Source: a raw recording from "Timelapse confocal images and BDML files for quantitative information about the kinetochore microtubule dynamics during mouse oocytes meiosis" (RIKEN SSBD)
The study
The authors ask how the kinase Aurora B/C and the phosphatase PP2A-B56 regulate attachment of kinetochores to microtubules in mouse oocytes.

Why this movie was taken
It is one of several recordings in a series following kinetochores and chromosomes in live meiosis I oocytes, in an experiment with the Aurora B/C inhibitor AZD1152. The archive labels every oocyte in the series as treated, but untreated controls may be included, so this oocyte's treatment is unconfirmed; dose and time of addition are unknown. Green is mEGFP-CENP-C (kinetochores); red is H2B-mCherry (chromosomes). Microtubules are not labelled, so attachments cannot be seen directly. Each frame is a maximum projection of 17 confocal planes 1 µm apart, so depth is lost. The field is 30 µm wide (0.059 µm per pixel), not the whole oocyte. There are 151 consecutive time points in five joined segments; the interval and real times are unknown. The file order was reversed to play forwards (inferred). The field was probably re-centred during imaging: sudden whole-field shifts are probably not chromosome movement, and chromosomes can leave the imaged volume. Planes were smoothed and contrast fixed, without registration or bleaching correction; faint speckle is noise.

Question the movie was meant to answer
How do the chromosomes and their kinetochores change in arrangement and position over meiosis I in this oocyte?

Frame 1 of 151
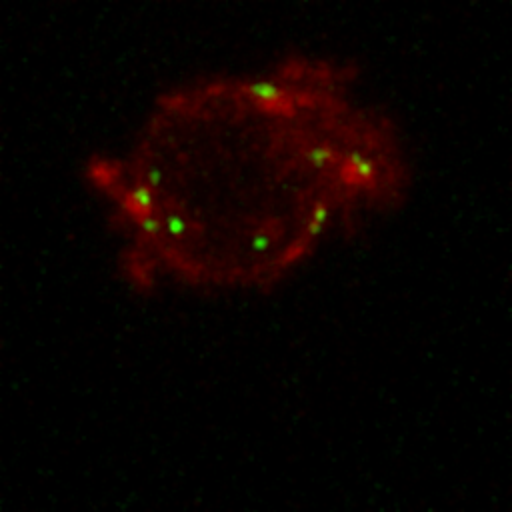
The chromosomes of this oocyte are still in, or only just leaving, the prophase I (germinal vesicle) state. H2B-mCherry chromatin forms a patchy shell around a nearly chromatin-free sphere roughly 10 µm across, probably the large nucleolus, with a few strands reaching outward. This resembles the "surrounded nucleolus" arrangement known from full-grown mouse oocytes (PMC11503394). mEGFP-CENP-C marks only about ten spots, mostly along this shell, whereas a mouse oocyte has 20 bivalents and so 40 pairs of sister kinetochores, each pair fused to act as one. Many centromeres are therefore probably clustered at shared patches of heterochromatin, though overlap in the projection, or kinetochores outside the imaged depth, would also lower the count. No individual bivalents can be distinguished and there is no metaphase-like alignment.

Normally, the nuclear envelope breaks down, chromosomes condense, and a spindle assembles without centrosomes. Each bivalent then turns its two homologous kinetochore pairs toward opposite poles, and separase cleaves arm cohesin so that homologues part. Aurora B/C phosphorylates kinetochore proteins to destabilise incorrect microtubule attachments, while PP2A-B56 opposes it and lets attachments stabilise. The series tests that balance with AZD1152, but whether this oocyte received it is unconfirmed. Kinetochore positions will report on attachment only indirectly.

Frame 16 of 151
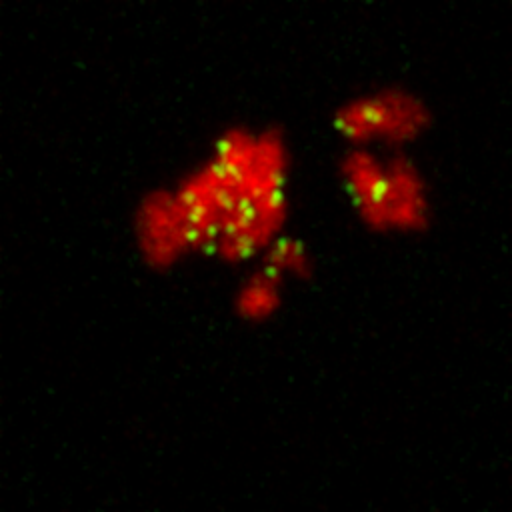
The oocyte has resumed meiosis I, and its chromatin has gone from a shell around the nucleolus to condensed prometaphase-like masses. The shell kept its size and its hollow centre through frame 8, then shrank sharply between frames 8 and 9 and had no hollow centre by frame 11. This fits nucleolar disassembly around nuclear envelope breakdown, known to be driven by CDK1, although the envelope is unlabelled. H2B-mCherry brightens as the same chromatin packs into less space.

Bright shared CENP-C patches then split, mostly between frames 12 and 14, giving roughly 25–30 spots instead of about ten. This supports the earlier idea of clustered centromeres, probably released as condensation separates the chromosomes, perhaps with microtubule forces helping.

One chromatin group had begun to part from the shell by frame 6 and is now two separate bodies, each with several kinetochores; probably it was not carried inward by the collapse. Other chromosomes are emerging from the main mass, but no plate or common axis exists yet, and nothing here distinguishes treated from untreated.

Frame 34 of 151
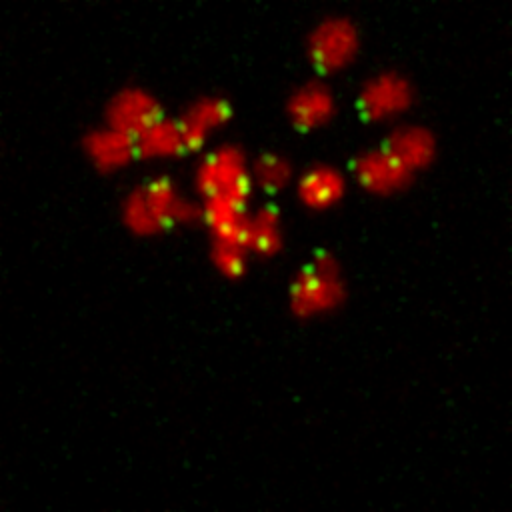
The oocyte is in prometaphase I, and its chromatin has resolved into individual bivalents. The main mass loosened by frame 25 and broke apart by frames 28–31, and the two outlying bodies proved to be about five chromosomes. H2B-mCherry now shows many compact bodies, often with two CENP-C spots each. The total of roughly 35–40 is close to the 40 fused sister pairs expected, so the centromere clusters have largely separated.

Most peripheral bivalents hold both kinetochores on the side facing the group's middle, with arms outward, and some have moved farther out. In mouse oocytes, chromosomes are known to spread over an early microtubule ball, with arms pushed outward by polar ejection forces and kinetochores often held by lateral contacts. That probably explains this pattern, but the ball is unlabelled.

Paired spots sharing one face suggest most bivalents are not yet bioriented or stretched. There is no plate, and such early behaviour does not reveal the treatment.

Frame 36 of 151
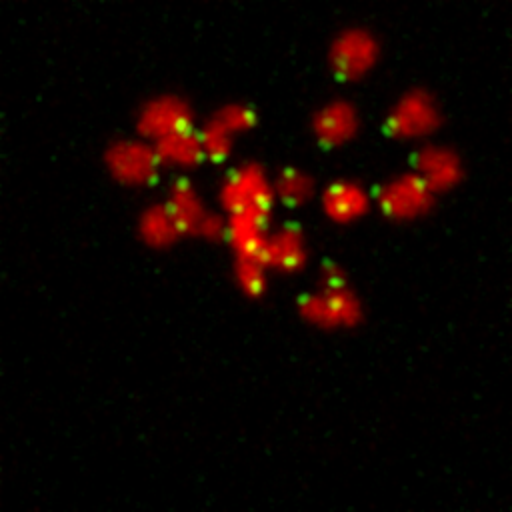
The bivalents of this oocyte remain in prometaphase I, turning and shifting locally while the group keeps its layout. Most peripheral bivalents still face the interior with both kinetochores, which supports the earlier picture of chromosomes spread around an early microtubule ball. Their shared drift in one direction probably reflects oocyte or field movement, not congression.

A few kinetochores move relative to their neighbours. In the lowest pair of bivalents, two adjacent CENP-C spots go from about 1 to 1.9 µm apart, and the outer one now sits at the end of its chromatin. Two spots in the lower part of the left group also separate, mostly after frame 35. Microtubules may be starting to pull homologous kinetochores apart, but bivalents rotating into the image plane would look the same, and which spots are partners is uncertain.

There is still no plate or common axis. These small, uncoordinated changes fit changing or lateral attachments, and they cannot reveal whether Aurora B/C is inhibited.

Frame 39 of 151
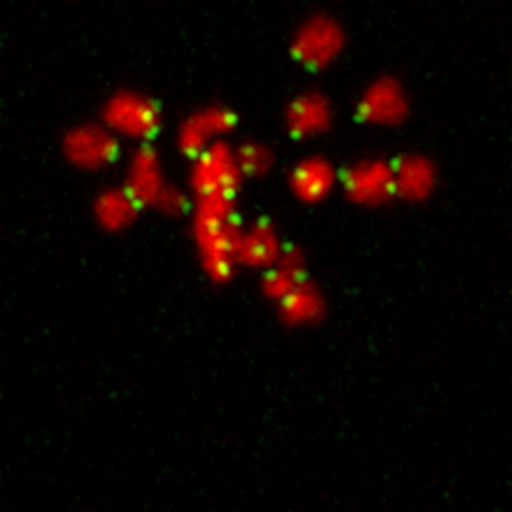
The oocyte remains in prometaphase I: its bivalents keep turning and changing neighbours, with no congression. Beyond the shared drift, one upper-left bivalent separates from the curved bivalent beside it and comes to overlap its outer neighbour, mostly between frames 37 and 38. On the opposite flank, two overlapping bivalents swing into a row, both CENP-C pairs still facing inward. Such individual moves suggest kinetochores exchanging or sliding along unseen microtubules, though depth changes contribute.

A few chromosomes may be closer to biorientation. The curved bivalent carries CENP-C at both ends, about 3 µm apart, and an angular left bivalent appears to span about 4 µm. Neither span grew clearly, so neither shows new stretching, and their axes differ.

The lowest pair rotates without its outer spots separating further, staying mostly near 1.8 µm, so their earlier parting has not continued. The elongated central mass is several overlapping bivalents, not demonstrably a metaphase plate. Treatment remains undetermined.

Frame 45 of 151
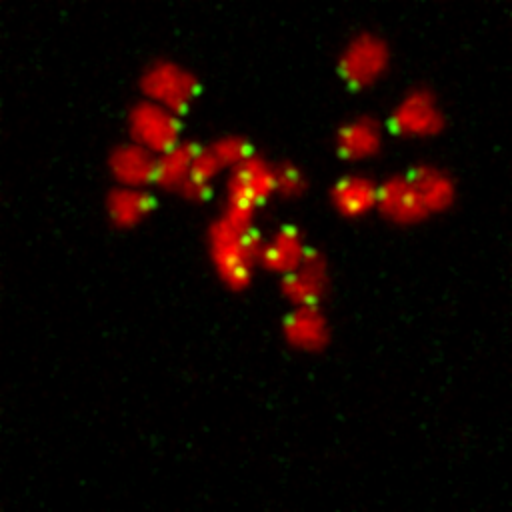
The oocyte is still in prometaphase I: its bivalents are sorting side by side around the periphery rather than congressing to a plate. In the upper-left group, two overlapping bivalents come apart between frames 41 and 43, completing an arc of four that all keep their CENP-C spots facing inward. The pairs resolvable here stay only about 1.3 µm apart, without obvious stretch. This fits the earlier picture of arms pushed outward around an unseen microtubule ball, probably with lateral kinetochore contacts.

Inside the arc, the angular and curved bivalents draw together. The curved one straightens by frame 43, but its end-to-end CENP-C distance only fluctuates around 3.0–3.6 µm, so tension is possible but unproven. The angular one's apparent 4 µm span falls to about 2.7 µm, weakening the case for its biorientation, although partner identity and rotation in depth are uncertain.

The central column kinks and narrows at its middle, supporting overlapping bivalents rather than a plate. Treatment remains undetermined.

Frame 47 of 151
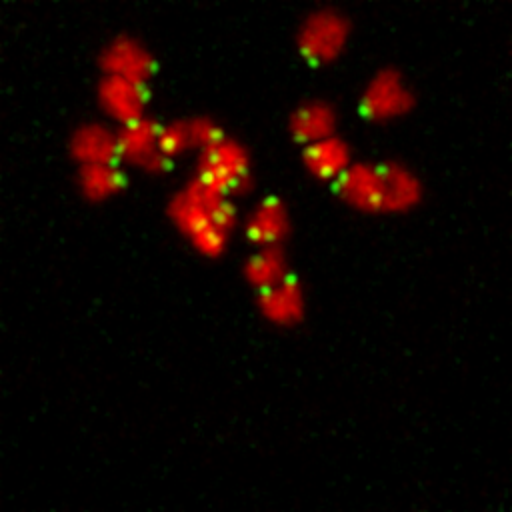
The oocyte is still in prometaphase I, and its bivalents are rearranging with their neighbours rather than being stretched toward opposite poles. Beyond the abrupt whole-field shift, the small bivalent beside the central column moves steadily about 1.5 µm toward it and overlaps its flank. The column also becomes shorter and broader as the overlapping bivalents shift. This local gathering could be early inward transport along microtubules, but depth changes could also contribute, and no plate has formed.

At the periphery, the recently completed arc of four splits into two close pairs by frame 46. On the opposite flank, two bivalents come into contact by frame 47. Most outer CENP-C pairs still face inward, which probably reflects continued lateral attachment as arms jostle over the unseen microtubule surface.

The curved bivalent's end-to-end CENP-C distance slips from about 3.3 to 2.9 µm, and the angular one's from 2.7 to 2.2 µm. Neither supports increasing bioriented tension, though tilt in depth could shorten both. Treatment remains undetermined.

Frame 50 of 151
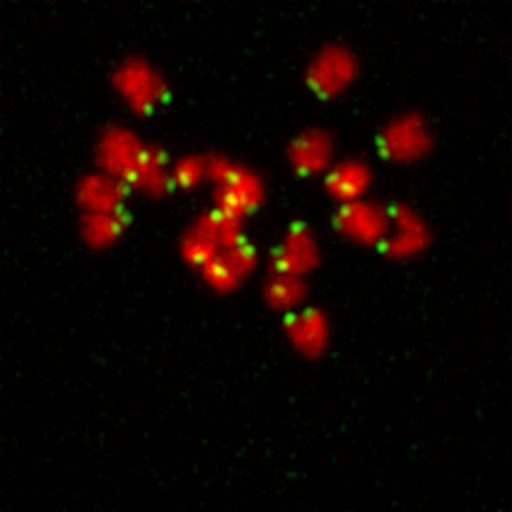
The oocyte is still in prometaphase I. Its outer bivalents are changing partners around the unseen microtubule surface, and none has moved to a common plate. Beyond the shared drift, the upper-left close pair comes apart: its centres go from about 2.2 to 4.1 µm, while the inner member closes on the lower pair. These contacts look passing, so they are probably jostling rather than linkage. The lowest bivalent also pulls clear of its neighbour, with both CENP-C spots still facing inward.

The clearest change is in the outer bivalent on the opposite flank. By frame 50 it has parted from its partner as a crescent opening inward, with CENP-C at both tips; the spots widen from about 1.6 to 2.2 µm, mostly between frames 48 and 49. Microtubules may be drawing its homologous kinetochores apart, but rotation could produce the same view. The curved bivalent stays near 2.9 µm, so there is no general rise in tension.

The lower central column opens into distinguishable lobes, further evidence against a plate. Treatment remains undetermined.

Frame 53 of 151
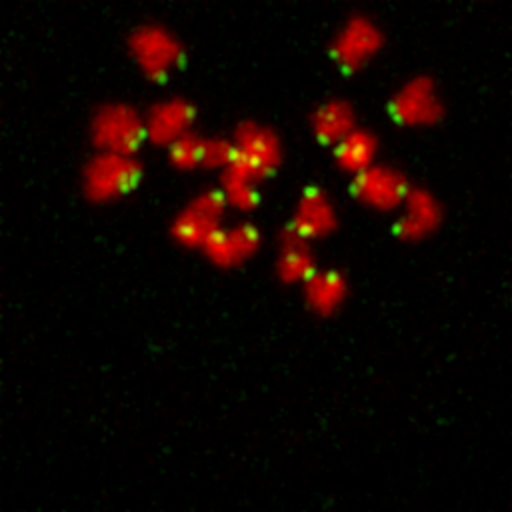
The oocyte remains in prometaphase I, its bivalents still exchanging neighbours rather than congressing. The clearest event is at the foot of the central column: two bivalents that had been overlapped there, one lying obliquely and one U-shaped, part from the chromosomes above them. Two neighbouring CENP-C spots separate steadily from about 0.7 to 2 µm, but each ends up on its own chromatin body, so this is probably different bivalents moving apart, not homologues being stretched.

Both freed bivalents carry spots near opposite ends, compatible with biorientation. However, their spans show no net growth (about 2.7 and 2 µm) and their axes differ. The crescent also stays near 2.2 µm, so its earlier widening has not continued.

The angular bivalent leaves the inner cluster instead, swinging up into the left arc beside its neighbour while still reaching the curved bivalent, which makes CENP-C partners there ambiguous. The two lower members of the arc overlap by frame 53. The outermost bivalents still face inward with closely paired kinetochores, probably still laterally attached. Treatment remains undetermined.

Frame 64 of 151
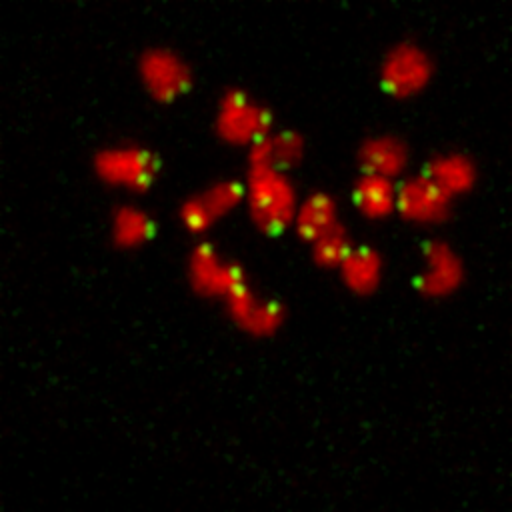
The oocyte remains in prometaphase I, with individual bivalents moving inward or outward but no shared plate. On the flank opposite the arc, an outer bivalent approaches its inner neighbour, their centres closing from about 5.4 to 2.2 µm, mostly after frame 57. Its CENP-C spots face inward throughout and widen to nearly 2 µm by frames 60–61, then narrow again. This probably reflects kinetochore-led transport along unseen microtubules, although tilt could alter the pair's apparent width.

The angular bivalent, by now the arc's inner member, crosses to the central column with its spots only about 2–2.6 µm apart, which further weakens its case for biorientation. Left behind, a previously hidden bivalent appears at frame 59, then overlaps its upper neighbour, showing that the lower body was two bivalents.

The curved bivalent comes free as a straight rod with CENP-C at both tips, the best candidate for biorientation. Its span peaks near 3.8 µm, then returns to 3.1 µm, so any tension is not sustained. The oblique bivalent freed from the column folds into a U instead, its span falling from 2.7 to about 1.9 µm with both kinetochores facing the group's interior. The column compacts, then releases a dimmer bivalent by frame 62. Treatment remains undetermined.

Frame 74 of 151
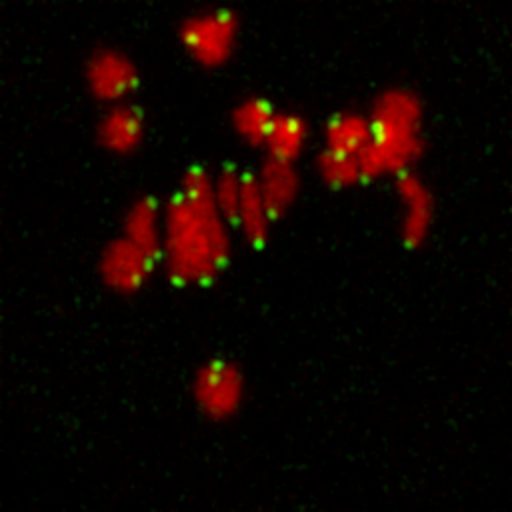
The oocyte is moving from scattered prometaphase toward biorientation: several bivalents now stretch along one shared axis, the first strong sign of opposing poleward forces and probably of a bipolar spindle.

A slim bivalent leaves the central column by frame 66 and holds CENP-C at both ends, about 4 µm apart, through frame 74. This sustained span argues for stable tension. Its dim neighbour lengthens from about 1.8 to 3.2 µm, mostly between frames 67 and 72. The curved bivalent and the two freed earlier from the column's foot gather side by side by frame 71, with kinetochores at opposite ends of the group, beginning a plate. The crescent straightens abruptly after frame 72, from under 2 to about 4.1 µm. Rotation could contribute, but its thinning supports real stretch.

Congression is incomplete. The column's rounded body moves along the stretch axis to lie about 8 µm from this incipient plate, while the earlier angular bivalent retreats the other way, both kinetochores leading outward, probably pulled toward one pole. Treatment remains undetermined.

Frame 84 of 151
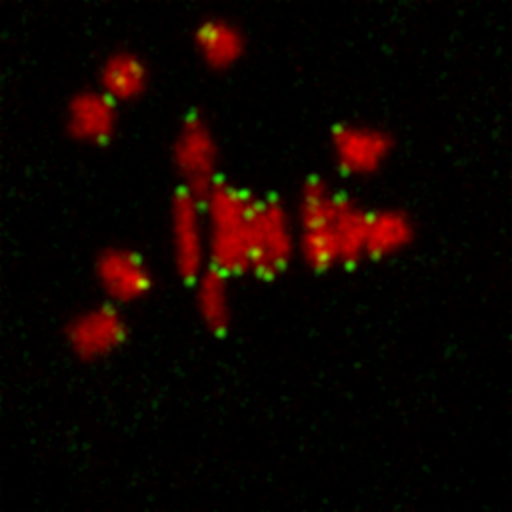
Most of this oocyte's central bivalents are now bioriented and drawn into a plate, apparently by a functioning bipolar spindle. The staggered groups come level along an almost unchanged stretch axis, leaving opposed CENP-C rows roughly 4–5 µm apart. This supports congression along microtubules rather than spindle rotation. A slim bivalent on the plate's flank lengthens from about 4 µm through frame 78 to 5–6 µm from about frame 80, evidence of sustained poleward pull.

Recruitment is piecemeal. One upper bivalent joins the plate by frame 81. The upper poleward straggler turns round, both kinetochores facing the plate by frame 78, then stretches from about 2 µm at frame 80 to just over 5 µm by frame 83 as it approaches, so reorientation and tension precede full alignment. The column's rounded body, about 8 µm beyond the plate, comes back toward the equatorial level but swings round to the plate's flank, where it overlaps another outlier at frames 80–82 and stays outside. The crescent reaches nearly 5 µm at frame 75, then its span shortens before it is obscured, so its stretch may not have lasted.

About six bivalents remain outside, mostly with both kinetochores on one face, and two stretched ones sit off the equator toward opposite poles. Alignment is incomplete; treatment remains undetermined.

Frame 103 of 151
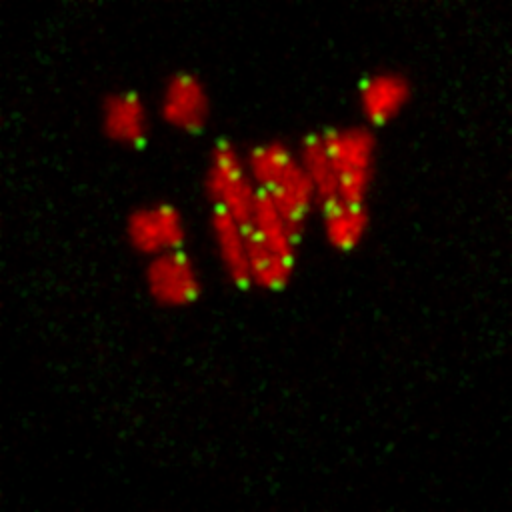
The oocyte keeps most central bivalents bioriented but cannot yet hold them at one equator, so the level plate of frame 84 was transient. By frames 87–90 stretched bivalents slide along the spindle axis, some lying end to end. They draw side by side by frame 97, scatter at frame 100 and are staggered again at frame 103. Resolvable CENP-C spans stay mostly near 4.5–5 µm, so bivalents probably shift as units, with opposing pulls present but poleward forces rebalancing as attachments change.

Recruitment continues. The top outlier, repeatedly cut off by the field edge, spans about 3.7 µm at frame 92, only about 1.7–2 µm with kinetochores toward the plate at frames 98–99, and nearly 3.8 µm again at frame 100. Its tension therefore probably comes and goes, unless tilt explains the change; it has probably joined the plate by frame 103.

Five bivalents remain clearly outside. The left four hold CENP-C pairs on their plate-facing sides or at their ends, roughly along the spindle axis and about 2–3 µm apart, suggesting lateral contacts or weak tension. No homologues have separated, so anaphase has not begun; treatment remains undetermined.

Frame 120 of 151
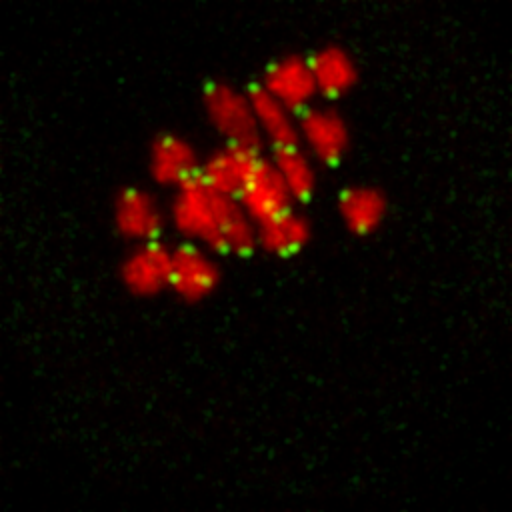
The oocyte keeps several bivalents bioriented but is losing plate order, with chromosomes spreading along a broad equatorial belt rather than aligning. The plate's flank opposite the left outliers loosens by frame 111 and, by frame 114, has broken into separate compact bivalents. Their CENP-C spots point along the spindle axis but lie only about 2–3.5 µm apart, suggesting weak tension or lateral contacts. One drifts clear by frame 120, so attachments there probably do not anchor chromosomes firmly.

Poleward pull persists elsewhere: a dim bivalent stays about 4–5 µm long off the equator from frame 106, draws level with a slim neighbour by frame 114, then projects outward again. It may be the former top outlier, in which case its earlier joining was transient.

Three left outliers cluster by frame 114; the fourth reaches the main mass only after frame 117. The stretch axis tilts gradually by roughly 15°, probably spindle or oocyte rotation. Anaphase has not begun; treatment remains undetermined.

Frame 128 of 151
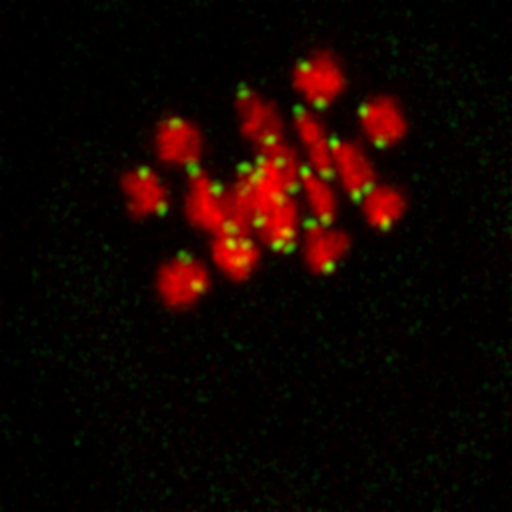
The oocyte is still losing plate order: a core of stretched bivalents is increasingly surrounded by compact ones on both sides of the equator. The fourth left outlier, which had only just reached the main mass, is free again by frame 123. A bivalent at the core's lower edge bulges out and is clear by frame 125, its CENP-C spots about 2.7 µm apart along the spindle axis. The left cluster also breaks up, and one member moves in to overlap the core by frame 127. Chromosomes thus enter and leave without being retained, probably through lateral or unstable attachments.

Pull persists on some bivalents. The slim one keeps a span near 4 µm, lying end to end with a 3 µm neighbour. Beside them, another slides along the axis after frame 127 to meet an outlier, keeping its span of just over 3 µm, so it moves as a unit. The dim bivalent sinks back toward the core, where its lower kinetochore becomes ambiguous.

Homologues remain joined; treatment remains undetermined.

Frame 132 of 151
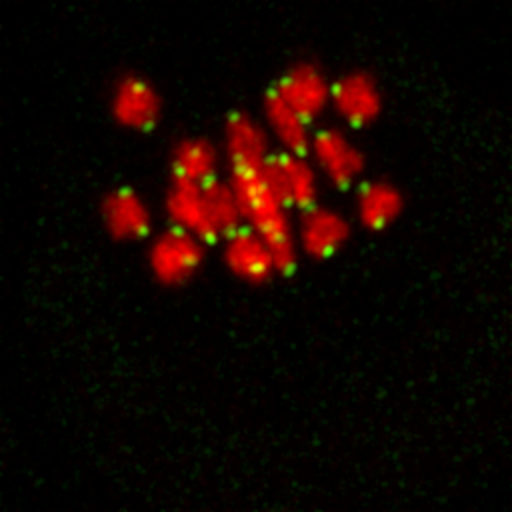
The oocyte's stretched core is thinning as bivalents slide poleward or slip out of it, so the equator is still not holding chromosomes. The upper-left outlier moves off, opening roughly a 3 µm gap from the kinetochore it had been touching, yet its own CENP-C span stays near 2.4 µm. It therefore moves as a unit. Behind it, a compact bivalent emerges from the core's left part by frame 132. On the opposite flank, the compact bivalent already clear of the core is left isolated as the rod above it withdraws: their nearest kinetochores go from about 0.5 to over 2 µm apart between frames 129 and 131, while its own span stays near 2.7 µm. A core bivalent also projects from the lower end, so the central column is now a narrow file of overlapping chromosomes.

Pull continues unevenly: a left-core bivalent holds about 4.5 µm and the slim one nearly 4 µm, while the latter's end-to-end overlap with its neighbour is lost. The bivalent that had met a right-hand outlier separates by frame 129, making that contact transient. Attachments probably generate force without balancing it.

Roughly 18–20 paired bodies are now distinguishable, consistent with joined homologues and no anaphase; treatment remains undetermined.

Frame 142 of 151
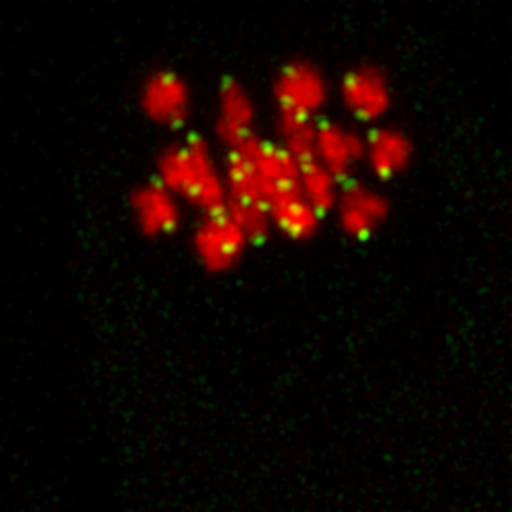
The oocyte partly regathers its core, so the narrow file seen at frame 132 was another transient state rather than steady loss of the plate. The compact bivalent emerging at the core's left is overlapped again by frame 134. The one at its lower edge merges back by frame 135, and the core's projecting lower tip is withdrawn or hidden by frame 139, leaving a broader, staggered mass.

Other bivalents keep sliding along the spindle axis. The dim upper bivalent moves out steadily, one kinetochore leading, with a span near 3 µm. The outermost right bivalent shifts about 2 µm toward the upper-right one, mostly between frames 135 and 137, while its CENP-C pair stays about 2.2 µm apart. The upper-left outlier's gap to the core's nearest kinetochore closes from nearly 4 to about 1.2 µm after frame 137.

Movement without matching stretch suggests motor-driven or lateral transport, or unbalanced attachments. Homologues remain joined, with no anaphase; treatment remains undetermined.

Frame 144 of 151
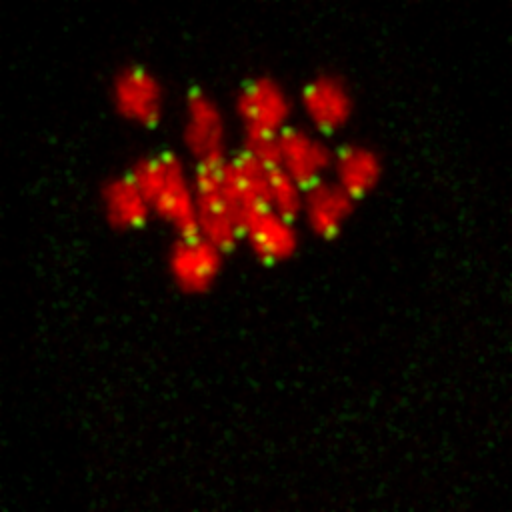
The oocyte still fails to hold its chromosomes at one equator: outer bivalents slide along the spindle axis past the core, each keeping its length. Beyond the shared drift, the left outlier moves more than 1 µm poleward along the core's left bivalent until their chromatin touches, with its CENP-C span steady near 2.6 µm. The lower-right bivalent moves the same way into its right-hand neighbour, keeping about 3.1 µm. The upper-left outlier's gap to the core reopens from 1.2 to about 2.1 µm, so its recent approach was transient. Most of this happens after frame 143, and supports lateral or unbalanced attachments.

A bright core bivalent projects from the lower edge again, so regathering is not lasting. The dim upper bivalent appears to stretch from about 3 to over 4 µm, but its lower kinetochore now lies among core spots, so renewed tension is uncertain. Homologues remain joined; treatment remains undetermined.

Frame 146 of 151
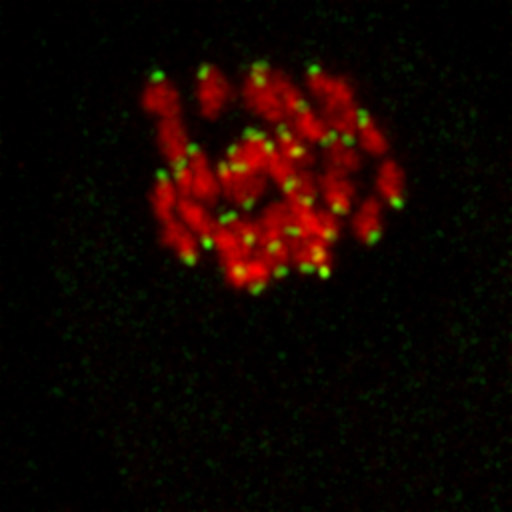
The oocyte has begun anaphase I, with homologues starting to part even though the chromosomes never settled at one equator. The change is abrupt. Outer bivalents keep CENP-C spans of about 2.5–3.2 µm through frame 145, then by frame 146 the left and upper-left ones thin and stretch to about 5 µm. The rightmost bivalent has apparently become two bodies separated by a chromatin gap, each with one kinetochore leading toward its own pole. The dim upper chromosome now also lies clear of the core, and an opening appears within the core.

Simultaneous stretching across the group fits separase cleaving arm cohesin after APC/C activation, though neither is labelled. Because the bivalents were staggered, the halves still intermingle rather than forming two clean sets.

The outliers' pull in both directions means at least some were probably bioriented by now, not simply laterally attached as suggested earlier. Anaphase from misaligned chromosomes is compatible with the checkpoint weakening known under Aurora inhibition, but meiosis I is also known to proceed with a few misaligned bivalents (PMC3898714), so treatment remains undetermined.

